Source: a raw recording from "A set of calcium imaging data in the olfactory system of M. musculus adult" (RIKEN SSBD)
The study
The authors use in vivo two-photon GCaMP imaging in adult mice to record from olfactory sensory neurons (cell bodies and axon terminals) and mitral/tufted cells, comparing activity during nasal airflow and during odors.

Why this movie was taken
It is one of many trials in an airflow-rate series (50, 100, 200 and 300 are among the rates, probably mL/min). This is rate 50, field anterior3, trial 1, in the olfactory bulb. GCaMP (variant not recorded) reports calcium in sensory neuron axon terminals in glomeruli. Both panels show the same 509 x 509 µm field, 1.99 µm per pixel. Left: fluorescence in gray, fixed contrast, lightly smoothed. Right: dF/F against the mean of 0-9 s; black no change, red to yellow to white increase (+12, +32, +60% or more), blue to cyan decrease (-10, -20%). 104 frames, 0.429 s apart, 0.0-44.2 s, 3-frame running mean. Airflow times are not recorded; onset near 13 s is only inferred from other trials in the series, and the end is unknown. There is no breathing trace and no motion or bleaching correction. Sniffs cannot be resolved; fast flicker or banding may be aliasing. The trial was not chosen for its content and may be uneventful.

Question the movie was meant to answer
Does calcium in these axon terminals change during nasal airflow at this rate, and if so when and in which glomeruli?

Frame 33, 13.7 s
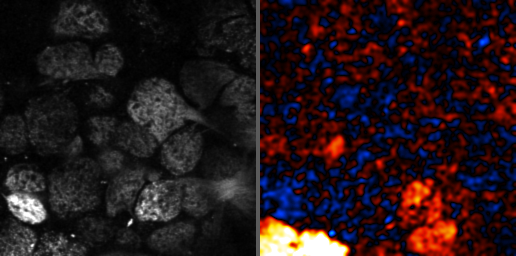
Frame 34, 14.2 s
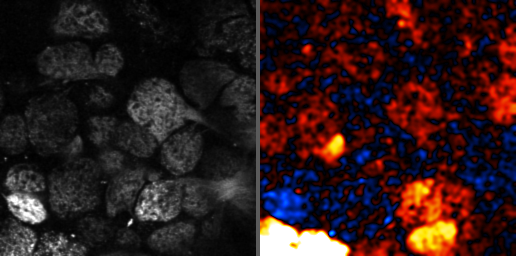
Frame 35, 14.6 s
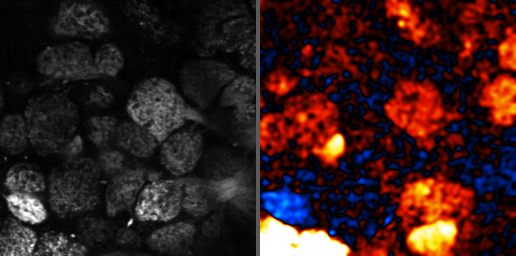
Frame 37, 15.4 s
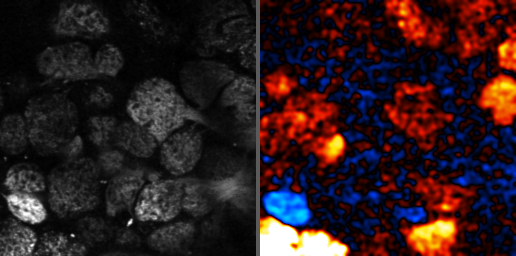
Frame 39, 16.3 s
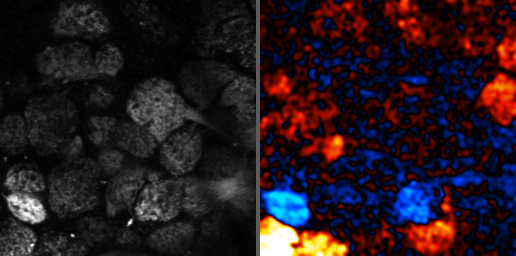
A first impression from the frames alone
Depth of suppression follows resting brightness, not size of the earlier excitation. Seen: the brightest glomerulus dips most (about 20%), the bright coarsely textured one next (about 14% or more), and moderately bright ones by about 5-9%. The dim leading pair rises more than 60% yet never undershoots. The glomerulus below the coarsely textured one was excited more strongly than it, yet dips less. If post-burst feedback set the dip, the strongest responders should undershoot most. Inference: resting brightness may partly report tonic firing, so inputs with high baseline activity have room to fall and quiet ones can only rise. Caveat: undeducted detector offset shrinks dF/F in dim glomeruli, although it would shrink their large rises too.

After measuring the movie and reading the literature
Some resting smell inputs dim during airflow
When air flows through a mouse's nose, one brightly glowing cluster of smell-nerve endings dimmed in all six recordings checked and a few others dimmed at low flow, but one field with 28 clusters cannot establish that resting brightness sets how far a cluster dims.

The first reader saw bright glomeruli dim most and proposed that brightness partly reports tonic firing. The decisive test, a red marker or silencing the nerve, cannot be run on these files. What can be checked leaves the dips standing and the rule unproven.

The clearest fact concerns one of 28 glomeruli, the brightest. It dims in six of six movies. At rate 50 it never rises first; at higher flow it falls further, from 19-23% at 50 to 26, 31 and 39% at 100, 200 and 300. Its resting brightness does not grow with this. Only one movie was opened at each higher rate, so the grading is a trend. The coarse glomerulus and the one below it undershoot after brief excitation in three of three rate-50 movies, but stay excited at 200 and 300.

The field-wide rule is weak. The displayed percentages keep an offset of about 0.063 units, which shrinks dim glomeruli. Correcting it takes the rank correlation from -0.37 to -0.22, and to -0.12 without the brightest. About four points of every dip in this movie are shared by weakly responding glomeruli, so the reader's 5-9% class is partly a field-wide shift. The bundle and three other bright glomeruli do not dip beyond 5%.

Several measurements favour the reader. The corrected correlation is negative in six of six movies, though significant in one, and in none without the brightest. Dips beyond 5% after shift removal occur in four of nine brightest and one of nineteen others here (p 0.026), but this is not significant in the two other rate-50 trials. My test has only 24-58% power for moderate slopes. A real but loose relation therefore remains possible. Changes in resting brightness and in dip between two trials correlated (-0.40, p 0.034), but not when the shared baseline was split (-0.26, p 0.18). The coarse glomerulus does not show them moving in step.

Lateral drift is too small to produce the dips, which recover; axial motion was not testable. Averaging blurs timing by about 0.4 s. Touching, strongly excited neighbours usually rise before the brightest falls, so presynaptic inhibition fits, as does peripheral suppression. Neither was tested.

Nearest opened paper: PMC7335155 reports inhibitory odor responses in the same terminals. Basal glomerular activity that depends on airflow is in PMC13116878, and the ambiguity of resting fluorescence in PMC9352350. What may be new is suppression by airflow rather than odor, but the source paper could not be read. I score this as a new case of a known kind, with the brightness rule undecided.

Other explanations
1. Resting F reports tonic calcium, giving bright inputs room to fall (reader): not excluded, 20% as a field-wide contributor to depth. For: negative rho 6/6; across 28 ROIs change in F0 against change in dip between 50_1 and 50_4 gave rho -0.40, p 0.034. Against: that test shares the baseline; with split baselines it is -0.26, p 0.18. AD, I, U, F are bright and do not dip.
2. Display offset and small numbers make the rule look stronger: offset contribution shown (G 6 -> 11%, M 3 -> 6%); it does not make A's or E's dips. 80% as contributor.
3. Field-wide shift of about -4% in this movie accounts for much of the 'moderately bright 5-9%' dips: shown, reference median -4.0 here versus +1.5 and +0.4 in other rate-50 trials. Source (drift, light, slow bleaching, global suppression) unknown.
4. Resting F is expression or axon density: untested. E's resting F fell 19% relative to references and A's 15%, so at least these are not fixed expression alone; focus could contribute.
5. Feedback scaled to prior burst: rho peak-dip +0.40 (wrong sign), but slow decay in C, D, K, N hides undershoot; without those and A -0.15 (p 0.49). Not excluded in E and G.
6. Lateral presynaptic inhibition of A by touching C/D: A crosses -4% at 13.7-14.6 s in 5 of 6 movies, after C passes +10% at 13.3 s, and deepens as C/D grow; 100_3 crosses at 12.0 s, before C, against this or noise. Cannot separate from peripheral suppression, and a lag also follows from indicator decay.

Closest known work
PMC7335155 (opened, passages), nearest for what survives: OSN axon terminals in mice; inhibitory responses are noted and more easily detected in glomeruli than in somata. Same: suppression in OSN glomeruli. Differs: odors, not airflow; no resting-brightness test in passages read.
PMC13116878 (opened, passages), nearest for the tonic idea: ratiometric basal calcium map, glomerulus-specific, reduced by intranasal TTX and nostril plugging. Differs: bulb neuronal indicator, no airflow-dip depth against basal level in passages read.
PMC9352350 (opened, passages): OSN glomeruli; says it is unclear whether baseline F means expression or spontaneous activity. Same ambiguity, no dip test in passages read.
PMC5676773 (abstract only): fly odor inhibition by reducing constitutive receptor activity.
Left as possibly new: airflow, not odor, suppressing one never-excited glomerulus more at higher flow; source paper unchecked.

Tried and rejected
Failed for my own reading: (a) E's resting F and dip moving in step: not after removing the field shift; (b) an 'artefact' verdict on the whole rule: power is only 24-58% for moderate slopes, and bright glomeruli are over-represented among dippers; (c) A falling together with its neighbours: it usually follows by 1-3 frames.
Processing: the 3-frame running mean blurs onsets by about 0.4 s; dF/F clipping hides A's depth and C/D's peaks; gray-panel clipping removes A's brightest pixels (14% pixel-frames), though A's displayed dip is even across F0 quartiles, -17.4 to -18.2%. Single focal plane, no projection; axial motion cannot be excluded. Lateral drift reaches 0.45 px in 200_2 and 0.6 px in 300_4, too small for a 30-40% fall in a 30-pixel-wide glomerulus.
Baseline fluctuation as a firing proxy: no relation (rho 0.14, p 0.48). Offset sensitivity in the four-trial average (50 x3, 100): restoring 0.063 gives rho -0.40 (p 0.034), removing a further 0.02 gives 0.00. True detector zero is unknown.

